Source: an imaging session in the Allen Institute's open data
# Familiar pictures hold VIP cells at different levels of activity in mouse visual cortex

VIP interneurons in visual cortex are best known for signals that have little to do with what is on the screen. They fire when a mouse runs, and when an expected picture fails to appear. The cells in this session did both. Yet while the mouse was working, their activity depended more on which of eight thoroughly familiar photographs was being flashed than on running speed, and about as much as on pupil size. One photograph held the population at roughly four times the level of another, and two thirds of the cells, spread over two visual areas, had the same favourite.

The high level took about five seconds to build. The response to a missing picture grew fourfold over the hour. Running became a powerful drive only once the mouse gave up the task. Together the results suggest a population that vision holds down, with a grip that depends on the picture, on recent history and on the depth of the cell.

## The circuit and the experiment

VIP cells, named for the vasoactive intestinal peptide they make, are inhibitory neurons that mainly target other inhibitory neurons. Their chief partners are somatostatin cells, which inhibit the dendrites of pyramidal cells and also inhibit VIP cells in return. When VIP cells win this contest, pyramidal cells are released and respond more strongly. Other work shows that locomotion favours VIP cells (Fu et al., 2014), whereas high-contrast patterns suppress them and favour somatostatin cells (Millman et al., 2020). Only VIP cells were recorded here, so everything said below about their partners is inference.

The Allen Institute imaged 112 VIP cells at once in a seven-month-old male mouse: 51 in primary visual cortex (V1) and 61 in the neighbouring lateral area (LM), in seven planes from 73 to 282 µm deep. Some of the faintest, mostly in upper LM, may be dendrites rather than cell bodies. Activity is given as the percentage rise in a calcium indicator's fluorescence above the cell's quiet baseline (ΔF/F), averaged over cells unless stated otherwise.

For an hour, a photograph flashed for a quarter of a second every 0.75 seconds, with grey between. It repeated for a variable time, here called a block, and the mouse earned water by licking when it changed. On 165 occasions a flash was omitted without warning. The mouse had met these pictures in 55 earlier sessions and omissions in seven. Five minutes of grey screen came before and after the task, and ten repeats of a 30-second film closed the session.

The mouse was impulsive. While it worked, it licked in bouts roughly every four seconds, spoiled 84% of trials by licking early, and typically set off on a short run as it licked. When it waited long enough, it caught 74% of changes and licked on 4 of 17 sham changes. It took its last reward in the 56th minute and missed the remaining 27 changes.

## 1. Most cells share one favourite picture

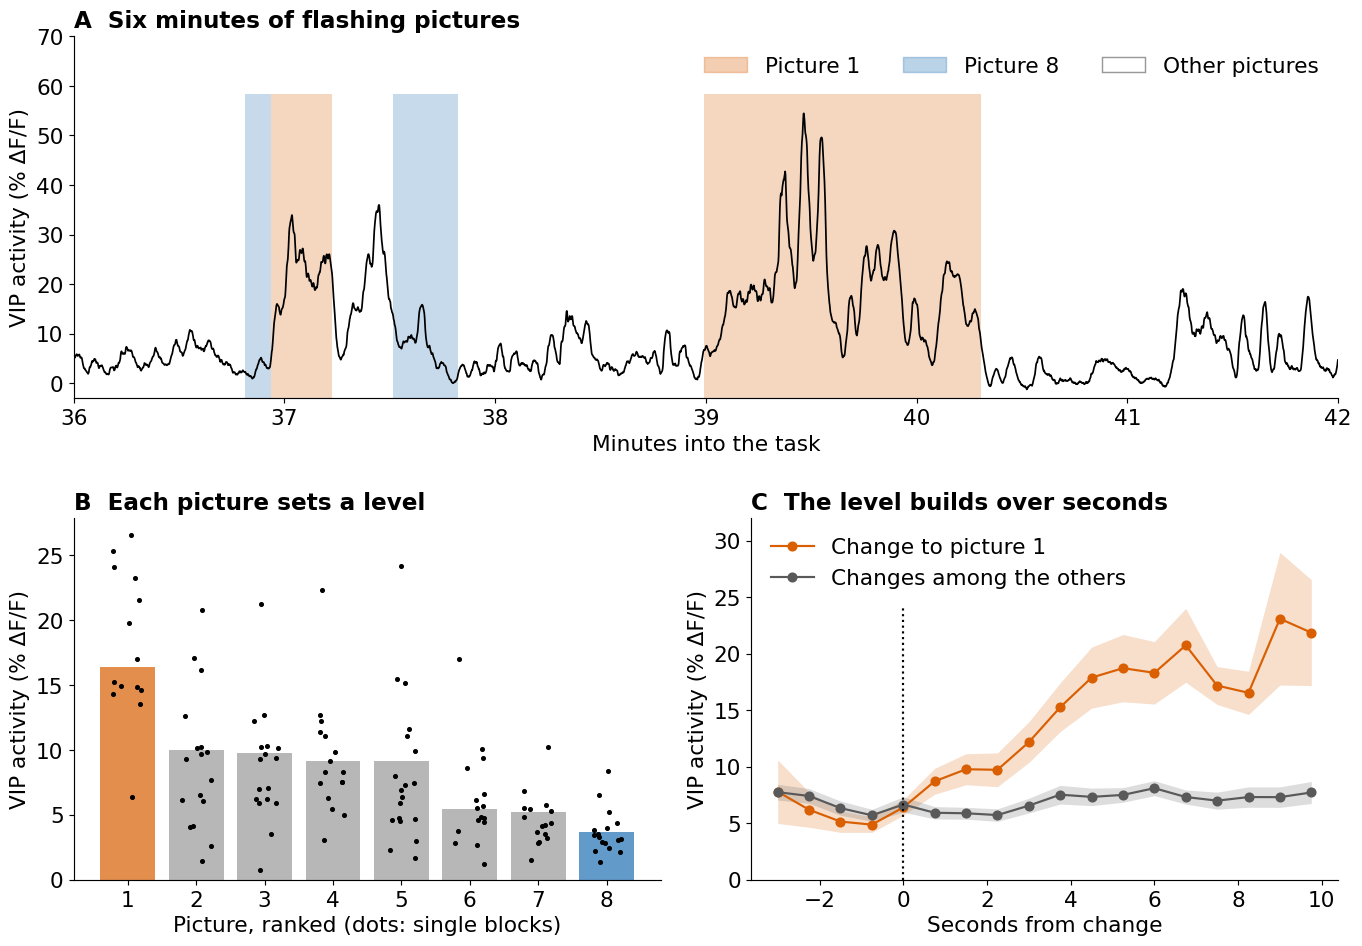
The level of population activity depended on the picture (panels A and B; shaded bands around lines, here and below, show standard errors). While the mouse worked, activity averaged 16.4% under the most effective photograph, called picture 1 here, and 3.7% under the least effective, picture 8. This gap is firmer than the ratio, which depends on where the quiet baseline is set. Picture 1 stood alone, four pictures shared a middle level of 9 to 10%, and three lay at 4 to 5%. The extremes were 13.7% against 4.0% in V1 and 18.6% against 3.5% in LM. The eight levels agreed between the two areas (correlation 0.85) and between alternate blocks of each picture (0.81).

For the most part, the cells did not divide the pictures among themselves. Picture 1 was the best picture for 74 of the 112. Cells that fluctuate together will share a favourite partly by chance, but with picture labels shuffled among blocks the leading picture typically won only 41 cells (p = 0.015).

Behaviour did not explain the levels. With the mouse standing still, pictures 1 and 8 gave 16.0% and 2.0%. After allowing for running, pupil size, licking and time in the session, 75 cells still depended on the picture. In held-out blocks, picture identity predicted 14% of the flash-to-flash variance in population activity, against 6% for running and 12% for running and pupil together. Most of the variance thus remained unexplained. Glow from the surrounding tissue made almost no difference to the result.

Even picture 1 did not excite the population in the ordinary sense. Activity fell when it appeared and rose in the grey that followed, as it did with the other pictures. Indeed, in the still mouse, 106 cells were more active on a continuous grey screen than during the flashes, with averages of 17.6% and 6.1%. Picture 1 left the cells at about their grey-screen level, and the other seven pushed them below it.

One likely mechanism is shared inhibition, although shared excitation between flashes could look the same. Somatostatin cells pool the activity of many pyramidal cells, so a picture that drives them poorly would spare nearly all nearby VIP cells at once. Picture 1 may simply have little contrast in the part of the visual field these cells serve. That is a guess, because the photographs themselves were not available for inspection.

## 2. The level builds slowly and collapses quickly

Picture 1 did not have its full effect at once (panel C above). Activity averaged 9.4% over the first three repeats after the change and 18.9% over repeats seven to twelve, reaching a plateau after about five seconds. It rose in all 14 blocks. When another picture took over, activity fell from 21% to 8% within about two seconds.

The mouse was usually still when a change came, then drank and ran again, which could mimic a slow rise. But it picked up speed equally after changes among the other pictures, when activity moved only from 5.7% to 7.7%. With running, pupil and licking allowed for, the rise remained in 12 of the 14 blocks. Nor is the indicator slow enough to account for it, since the signal lost more than half of an omission response within half a second.

VIP cells are known to grow more active during a sustained high-contrast stimulus while most somatostatin cells weaken (Heintz et al., 2022). A similar process could operate across flashes. If the inhibition evoked by one picture fades with repetition, VIP cells would gradually escape, and their own inhibition of somatostatin cells would help them along. A new picture would recruit fresh inputs and restore the suppression at once.

## 3. The response to a missing picture grows over the hour

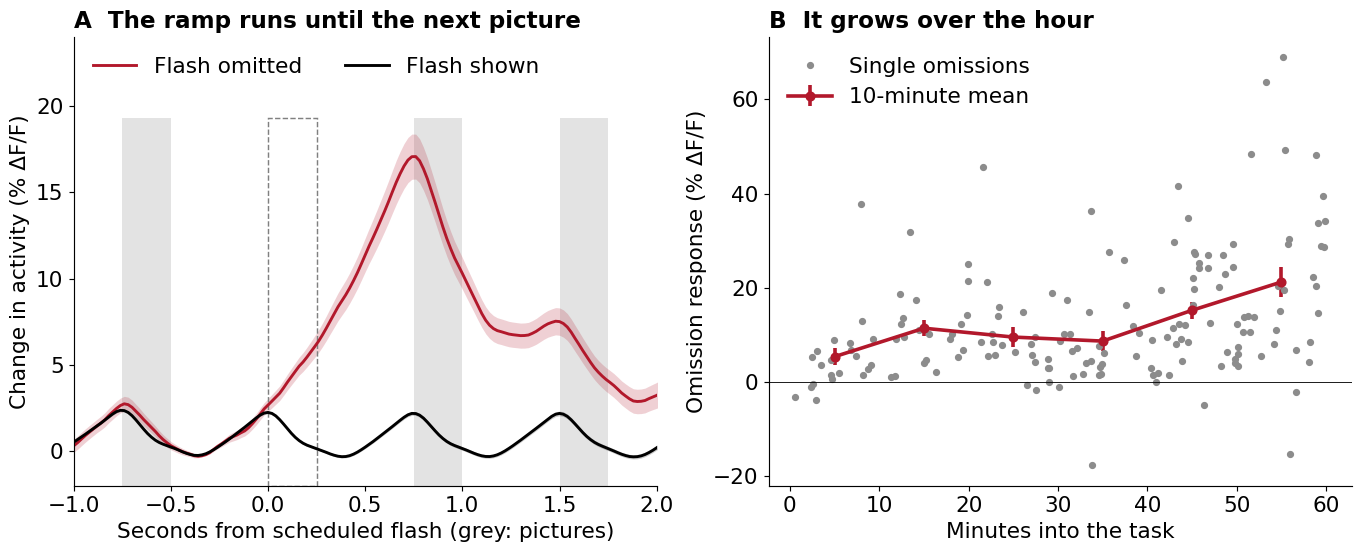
The cells showed the established pattern for familiar pictures (Garrett et al., 2020). In 89 cells, activity ramped up during each grey interval and was cut off by the next flash. When a flash was omitted, the ramp carried on (panel A). It reached 17% above its trough, compared with about 2% in an ordinary cycle, and turned down within about a tenth of a second of the next picture. Omissions raised activity in 108 cells and lowered it in none. V1 and LM reached half height at 0.43 and 0.40 seconds after the missing flash, with no reliable leader.

Less expected was the change over the session (panel B). The omission response, meaning the further rise after the flash was due, averaged 5.2% in the first ten minutes and 21.0% in the last ten. It grew in 101 cells. The first ten omissions produced almost nothing, 1.1% on average. Single responses varied widely, but the average had reached its final size before the mouse quit.

Resting fluorescence was nearly the same at both ends of the hour. Running made no difference either: responses were 13.1% in the still mouse and 13.6% in the running mouse. The pupil widened over the hour, but time still predicted the response once pupil size was allowed for, and the reverse was not true.

The response also depended on which picture was being repeated, ranging from 6% to 20% (p = 0.03, or about 0.01 after allowing for time and behaviour). Earlier work on this task describes the omission signal as carrying no information about the picture (Najafi et al., 2025). Here at least its overall size did, although each picture contributed only 15 to 27 omissions.

A pure surprise signal might be expected to shrink as omissions accumulate. This one grew, and the ordinary ramp between flashes grew with it, from 1.1% to 3.7%. That favours a single process of recovery from each picture's suppression, which an omission allows to run for longer. Electrical recordings in this task likewise show firing that ramps through omissions without interruption (Nitzan and Buzsáki, 2025). One result does not fit the simplest version: pictures with a high standing level, or a steep ordinary ramp, did not have systematically larger or smaller omission responses. The cause of the growth is unknown, and waning thirst and slowly weakening inhibition are both candidates.

## 4. Running at the same speed has two different effects

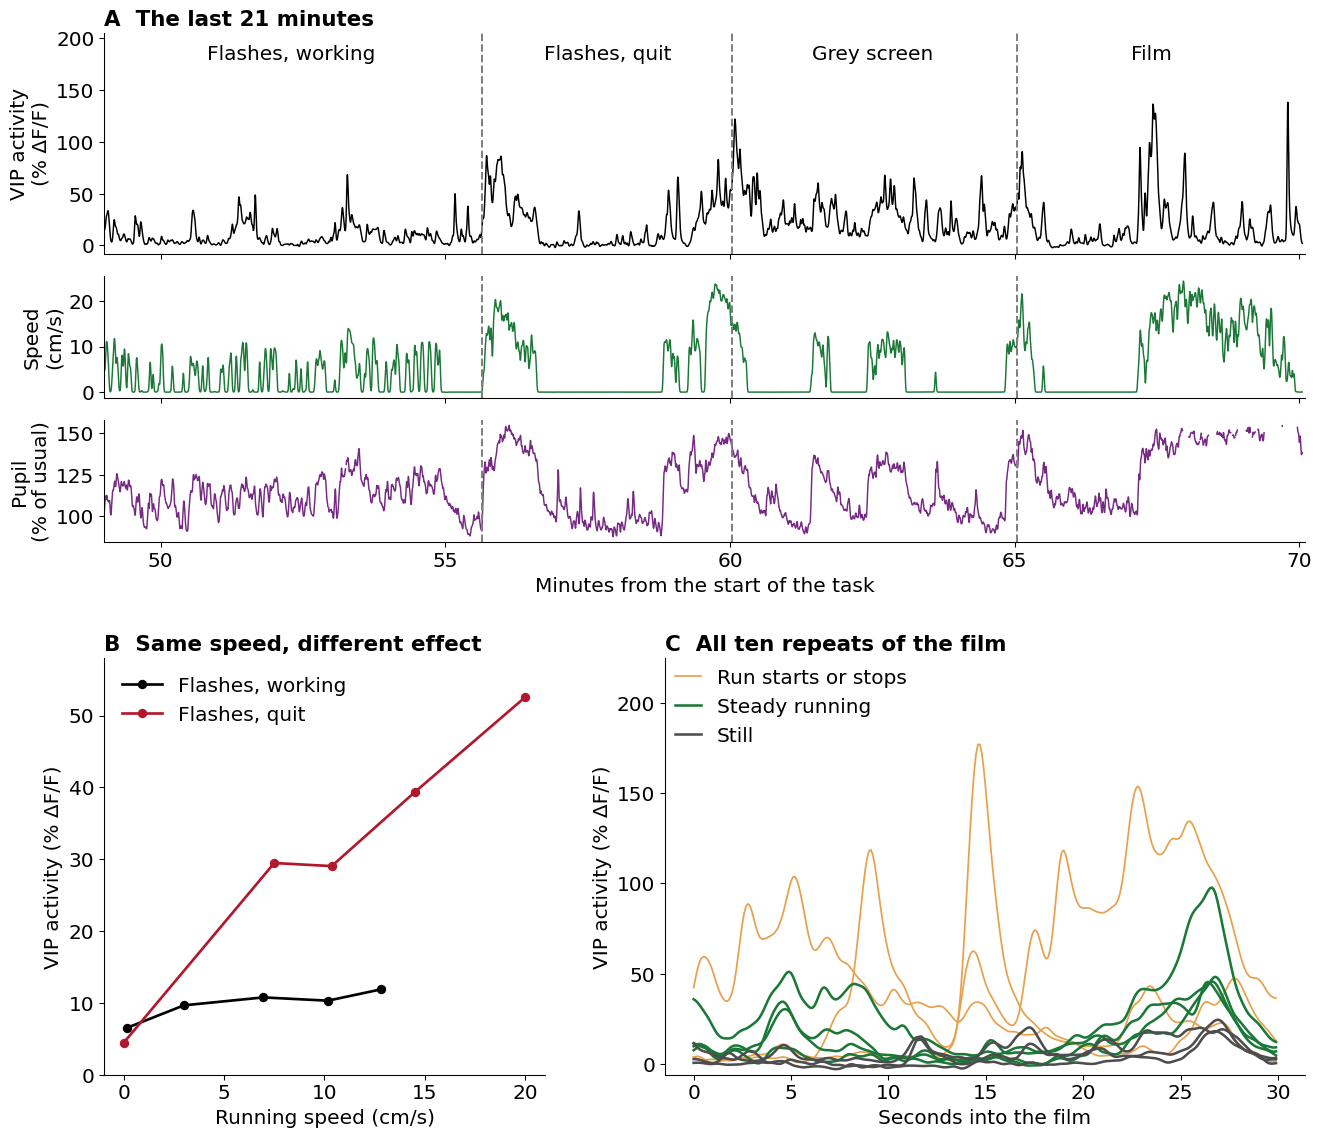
While it worked, the mouse made 331 runs with a median length of 3.4 seconds, and 97% began within a second of a lick, against about 60% expected by chance. The VIP population followed these only loosely (correlation with speed 0.22). Activity rose from 6.5% at rest to 10.6% at moderate speeds of 5 to 12 cm/s, and the curve was nearly flat across speeds (panel B).

After the last reward, the same pictures kept flashing but the mouse changed its habits (panel A). It alternated a long rest with runs lasting up to 57 seconds. Activity now went from 4.4% at rest to 29% at the same moderate speeds, and its correlation with speed was 0.81. Gradual drift is an unlikely explanation, because in the last ten minutes of work such running still gave only 12.6%.

The pupil was a third wider in the late runs than in working runs of similar speed, and a sixth wider than in those of the last ten minutes of work. Even during work, activity was higher when the pupil was wide and when a run had lasted longer. The cells therefore probably follow the arousal that accompanies sustained running, perhaps conveyed by acetylcholine, more closely than the movement itself. The brief runs attached to licking may recruit little of it. However, the late period holds only five runs, and quitting, run length and pupil size all changed together.

## 5. One passage of film recruits most cells, and the boost from running fades

The mouse stood still through three repeats of the film and later ran steadily through four (panel C above). In both states the population was most active near the end. During steady running, 81 cells peaked between seconds 22 and 29 of the 30-second clip. As with the photographs, most cells wanted the same thing.

Activity in that passage was three times higher during steady running, 40% against 13%. In a quiet passage around seconds 10 to 13 the two states differed little, 6% against 4%. There the cells stayed near baseline in three successive repeats while the mouse ran with a widely dilated pupil, so arousal alone did not guarantee activity.

The other three repeats, in which a run started or stopped, show that the film's hold was not absolute. In two of them the mouse reached the quiet passage within half a minute of setting off, and activity there was 33% and 28%. As the second of these runs went on, activity in the passage fell to 14% and then 4% on successive repeats, although the mouse ran faster. The last repeat contained the largest burst of the whole session, about 180% ΔF/F, at second 15, where the cells were usually quiet.

The scene thus seems to shape when the cells are active, while running adds a drive that is strongest in its first half minute or so and can then break through even an unfavourable passage. This rests on only two runs. The dependence on the scene agrees with the finding that weak stimuli recruit VIP cells in running mice while strong ones suppress them (Millman et al., 2020). Whether the favoured passage is in fact low in contrast could not be checked.

## 6. Upper and deeper cells weigh their inputs differently

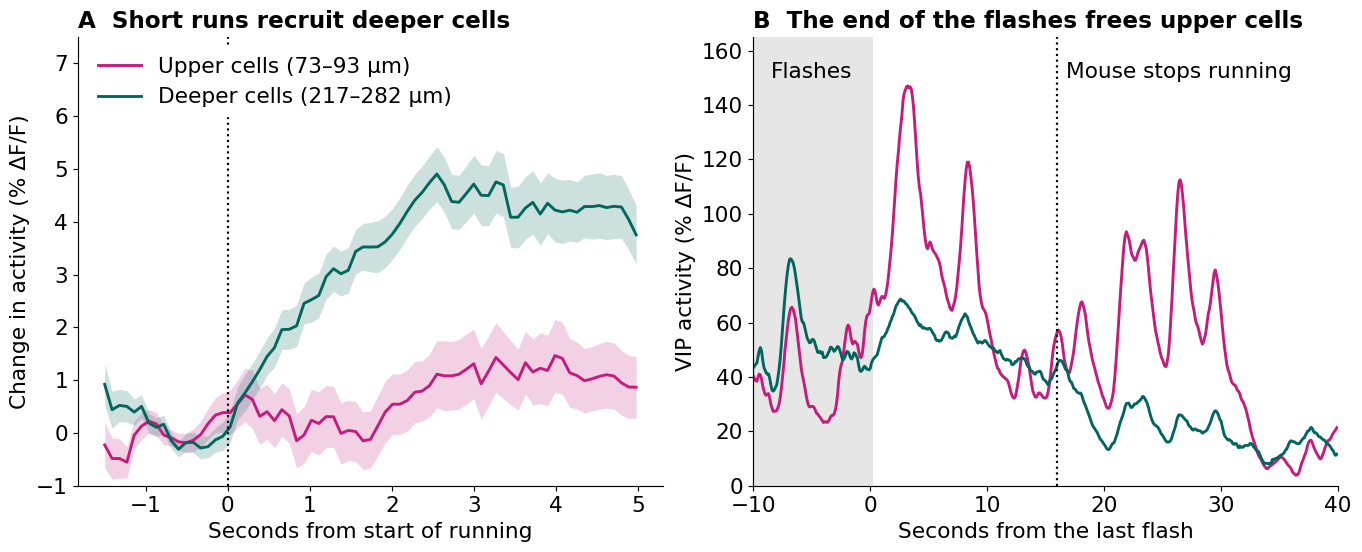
The 50 cells at 73 to 93 µm, probably near the lower border of layer 1, differed from the 25 cells at 217 to 282 µm. At the start of a short run, deeper cells rose by 3.7% and upper cells by only 0.6% (panel A). Continuous grey reversed the order, adding 12.8% to upper cells and 6.2% to deeper ones, relative to the flashes. Both differences held in V1 and in LM separately. Running during the task was a stronger influence than the grey screen for 15 of the 25 deeper cells, but for only 4 of the 50 upper cells.

The end of the task showed the contrast vividly, although it happened only once (panel B). Two to five seconds after the last flash, upper cells had risen by 84% ΔF/F and deeper cells by 11%, while the mouse was slowing down. The population peaked after 3.3 seconds, far beyond the time allowed by an omission. Upper cells went on producing large waves for half a minute, even after the mouse had stopped.

Deeper cells tracked the stimulus more closely. Their ramp between flashes was twice as large, 3.3% against 1.5%. They reached half their omission peak at 0.34 seconds, against 0.45 for upper cells, though this lead is statistically marginal. The size of the omission response was similar at both depths.

The division is not sharp, nor confined to layer 1. The 23 cells at 150 µm in V1 behaved like upper cells, whereas the 14 at 174 µm in LM responded strongly to both running and the end of the flashes. Upper cells also joined in the long runs after the mouse quit, and each depth in each area is just one field of view. Still, VIP cells comprise several molecular types, including one provisionally assigned to layer 1, and interneuron subtypes differ in their sensitivity to brain state (Bugeon et al., 2022). A reasonable guess is that deeper cells take more of their input from the local visual circuit and upper cells more from long-range fibres in layer 1.

## 7. Rare bursts sweep both areas, often without an evident trigger

At a typical moment during work, 2% of the cells were strongly active. On 19 occasions, at least half were active together. Cells shifted independently in time never exceeded 19%. These bursts were the largest of a continuous range of shared fluctuations, and about 70 events recruited at least 30% of the cells. Eight of the 19 followed an omission. The other eleven arose during ordinary repeats, about ten seconds or more after any change or reward.

These eleven lasted one to five seconds and averaged 62% ΔF/F at their height, over three times the mean omission peak. Each involved more than 40% of the cells in both V1 and LM, and upper cells rose more than deeper ones (70% against 42% ΔF/F). Four occurred with the mouse standing still. Neither speed nor pupil size changed consistently. In most the brain moved little more than usual, but the largest came with a jolt and a widening pupil, so unrecorded body movements may lie behind some.

Six of the eleven fell within three blocks of picture 1, which filled only 12% of the time. The numbers are small, and a population that is already more active needs less of a push to reach a burst. Because the bursts spanned two areas, the push probably came from a common source, such as feedback or a neuromodulator.

## 8. Changes and rewards barely register

The events that mattered to the mouse did little to these cells. While it worked, a picture change briefly raised activity in at most 16 cells and lowered it in one. The population effect was under 1%, less than a tenth of the omission response, and came from the rewarded changes, which gave about 1.5%. Across 97 rewards, activity in the two seconds after delivery differed from the preceding level by 0.1 ± 0.7%. Six cells rose slightly and three fell.

Rewards activate most VIP cells across the cortex, including visual cortex, in mice first learning an auditory task (Szadai et al., 2022). The near absence of that response here may reflect long training, which makes the water predictable. It is also possible that the pause in running and the new picture masked a small reward signal.

## What this suggests about the circuit

In this one mouse, VIP cells in two visual areas largely rose and fell together. They were released by grey screens, gaps, one particular photograph and one passage of film, and the few long runs after the mouse quit greatly enlarged their activity. If they disinhibit pyramidal cells as they do in other experiments, then cortical gain during this task is not constant from one familiar picture to the next. It would differ severalfold in its VIP input, creep upward over seconds when a permissive picture repeats, and be reset when the scene changes. Recording somatostatin cells under the same pictures would test this directly: they should rank the eight in roughly the opposite order.

